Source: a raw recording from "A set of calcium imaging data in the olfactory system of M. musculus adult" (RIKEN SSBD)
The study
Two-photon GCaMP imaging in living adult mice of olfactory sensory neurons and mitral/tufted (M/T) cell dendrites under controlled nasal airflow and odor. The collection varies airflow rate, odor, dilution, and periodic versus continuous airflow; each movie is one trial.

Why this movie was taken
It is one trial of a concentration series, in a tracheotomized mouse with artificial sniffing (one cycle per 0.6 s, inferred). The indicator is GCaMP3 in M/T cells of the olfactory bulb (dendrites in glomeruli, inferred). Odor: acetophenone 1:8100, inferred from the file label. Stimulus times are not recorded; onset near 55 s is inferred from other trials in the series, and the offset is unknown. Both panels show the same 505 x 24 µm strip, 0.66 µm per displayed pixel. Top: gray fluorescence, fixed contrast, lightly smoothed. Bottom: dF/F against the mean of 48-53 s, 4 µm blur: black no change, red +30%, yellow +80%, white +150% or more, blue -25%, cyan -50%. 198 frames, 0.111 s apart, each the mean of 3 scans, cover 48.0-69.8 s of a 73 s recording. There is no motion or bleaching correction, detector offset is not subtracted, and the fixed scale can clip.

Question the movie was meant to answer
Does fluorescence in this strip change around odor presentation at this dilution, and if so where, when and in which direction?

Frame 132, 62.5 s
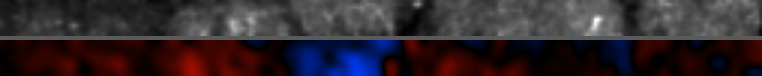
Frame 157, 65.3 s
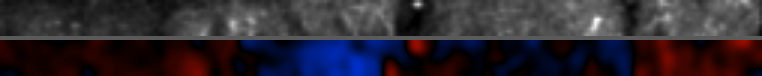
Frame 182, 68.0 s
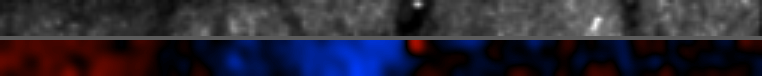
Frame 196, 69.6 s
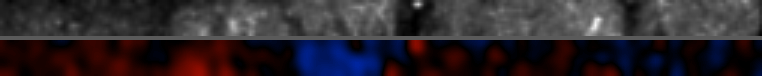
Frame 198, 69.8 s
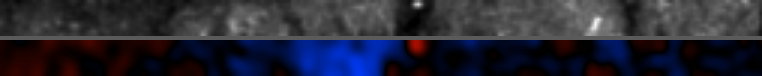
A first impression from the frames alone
M/T calcium stays depressed for over 7 s after excitation, with a disproportionately small sniff rhythm. After about 6 s of sniff-locked excitation, the M/T tufts fall about 13-16% below their own baseline and stay there to the end. Their sniff ripple is about 3-4% either side of the mean, against 7-8% before odor. A simple optical loss of 16% would shrink the ripple by only about 16%, not by half, so airflow transmission or M/T excitability itself is probably reduced. Neighbors show no matching lasting loss. The state outlasts typical GCaMP3 decay by a wide margin. Afterhyperpolarization, GABA-B or D2 presynaptic inhibition, sensory adaptation or residual odor antagonism are guesses. GCaMP3 nonlinearity at low calcium could exaggerate the ripple loss.

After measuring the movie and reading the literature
Glomerulus stays quieter after odor ends
After about six seconds of odor, the output-cell dendrites of one smell-processing unit in a mouse brain fell below their resting calcium level and followed each sniff only about a third to half as strongly for about the next seven seconds, until the movie ended, while three neighboring units were close to their resting state.

Blank trials, same-odor repeats, a calcium-insensitive channel and sensory-terminal imaging were not available, so the cause is untested. What follows rests on two trials in one field.

One glomerulus beside a wide dark gap is strongly excited by dilute acetophenone for about six seconds. Its calcium signal then falls with a time constant near 0.46 s and settles about 25% below rest in display-linearized gray, about 15% in the dF/F panel, until the movie ends. The sniff ripple is cut to a third, later to just under half. All 11 post-odor cycles lie outside the range of the 10 pre-odor cycles in mean and in ripple. The three other glomeruli are close to baseline, though one has transients and a dim region at far left ends 12% higher. The first reader's observation is confirmed.

The display could not have made it. Each frame averages three scans and the panels are smoothed, equally before and after odor; G2 is not clipped outside the odor. Offset changes the percent depth, not the ripple ratio. Lateral movement is under half a micron. Fine structure in this glomerulus does change, so a small depth shift may add a little.

The interpretation needs trimming. A ripple that shrinks more than the mean is not a second phenomenon: much resting fluorescence does not follow calcium. The neighbor silenced by acetophenone loses 88% of its ripple but 52% of its gray level, and mean loss per ripple loss is similar, if not identical, across all dips. Some tonic loss is probably added (inference from a rough linear model).

In the guaiacol movie 2 of 4 excited glomeruli dip and 2 of 4 stay elevated, including the most strongly excited. In all, 3 of 6 excited glomerulus-trials dip. The after-state is specific and does not follow from response size.

I favor adaptation of the sensory input, because M/T habituation after longer odor was traced there (PMC4585128, a check, the nearest paper opened) and resting glomerular calcium partly depends on airflow-driven sensory firing (PMC13116878). Intrinsic inhibition and lingering odor remain open. The residual ripple peaks some 50 ms early relative to neighbors, but this is clear in only 1 of 3 dips.

The probable source paper could not be read and may plot this trace. What is left as new is small: a measured drop in resting level and airflow ripple after a short odor, a new case of a known kind.

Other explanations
1. Peripheral adaptation or post-response silence of the sensory neurons, reducing airflow-evoked input. For: glomerulus-specific, lasts seconds; PMC4585128 attributes habituation to the periphery. Against: input not imaged; excitation in G2 stays high during odor; 3 of 6 excited glomerulus-trials show no dip, including the strongest (G4, guaiacol). About 0.45.
2. M/T-intrinsic or intraglomerular inhibition (afterhyperpolarization, GABA-B/D2). Fits the extra tonic loss; also not tested, and also meets the G4 objection. About 0.25.
3. Lingering odor acting on this receptor or through lateral inhibition. For: the residual ripple stays as phase-advanced as during odor; some guaiacol glomeruli stay excited, so odor may linger in that movie. Against: G1, suppressed by acetophenone, recovers within about 1 s. About 0.15.
4. Axial shift, bleaching or offset. Some texture changes in G2 (correlation 0.73-0.76). Against: G1 and G3 are within 2% of baseline, and a uniform gain loss would need 59% of G2's gray level to be pedestal, while the dF/F panel implies the true offset goes the other way. Main cause about 0.08.
5. Slow spontaneous state switching of M/T cells (PMC4254087). Against: such bursts are asynchronous among cells, and the dips start at odor end in both movies. About 0.07.
6. Residual ripple as contamination from neighbors. After odor, neighbors explain 35% of its variance, against 80% before; this does not support contamination as its main source.

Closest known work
Nearest: PMC4585128 (opened by search terms). Same: M/T-GCaMP2 glomerular responses fall for minutes after 30 s of odor, attributed to reduced peripheral input. Differs: it measures later test-odor responses. What is left as new here is the resting level and the airflow ripple after only about 6 s of odor, in 3 of 6 glomerulus-trials.
PMC13116878 (opened): basal glomerular calcium depends on airflow-evoked sensory firing and drops when the nostril is plugged. Differs: no seconds-long post-odor dip in the passages read.
PMC3610170 (opened): M/T glomerular signals modeled as summed sniff transients with habituation during odor; no post-odor undershoot in the passages found.
PMC6597857 (opened): M/T suppression under artificial inhalation; detection depends on baseline activity.
PMC11908152 (opened): excitation and suppression in M/T glomeruli across concentration; no post-offset analysis in the passages found.
PMC4254087 (opened): long silent periods in mitral cells; it reports simple odor responses without excitation-inhibition sequences, which differs from this dip.
PMC5719977 (opened, no match). PMC7335155, PMC7986538, PMC8127944, PMC6397952 (opened): nothing matching in the passages found.
PMC3761593 and PMC3098702 could not be opened.
All papers were read by search terms, not in full, so absence is weak evidence.

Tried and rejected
Optical loss or drift as the sole cause: rejected (neighbor glomeruli near baseline, ripple ratio 0.32-0.45), though a small contribution is not excluded.
Ripple loss as a separate, disproportionate effect: not needed, since the mean-versus-ripple slope is similar in an odor-silenced glomerulus.
Depression following from excitation size: rejected; G4 under guaiacol reached +250% and stayed +92%.
A general after-effect of excitation: rejected, 3 of 6.
Phase lead as a repeatable feature: not supported, 1 of 3.
Wrong sniff period as the cause of the phase lead: absolute phase depends on period, phase relative to neighbors does not.
Frame averaging, smoothing or clipping as the cause: rejected (a check and reasoning in the report).
Adaptation-review search refused, searches used up.

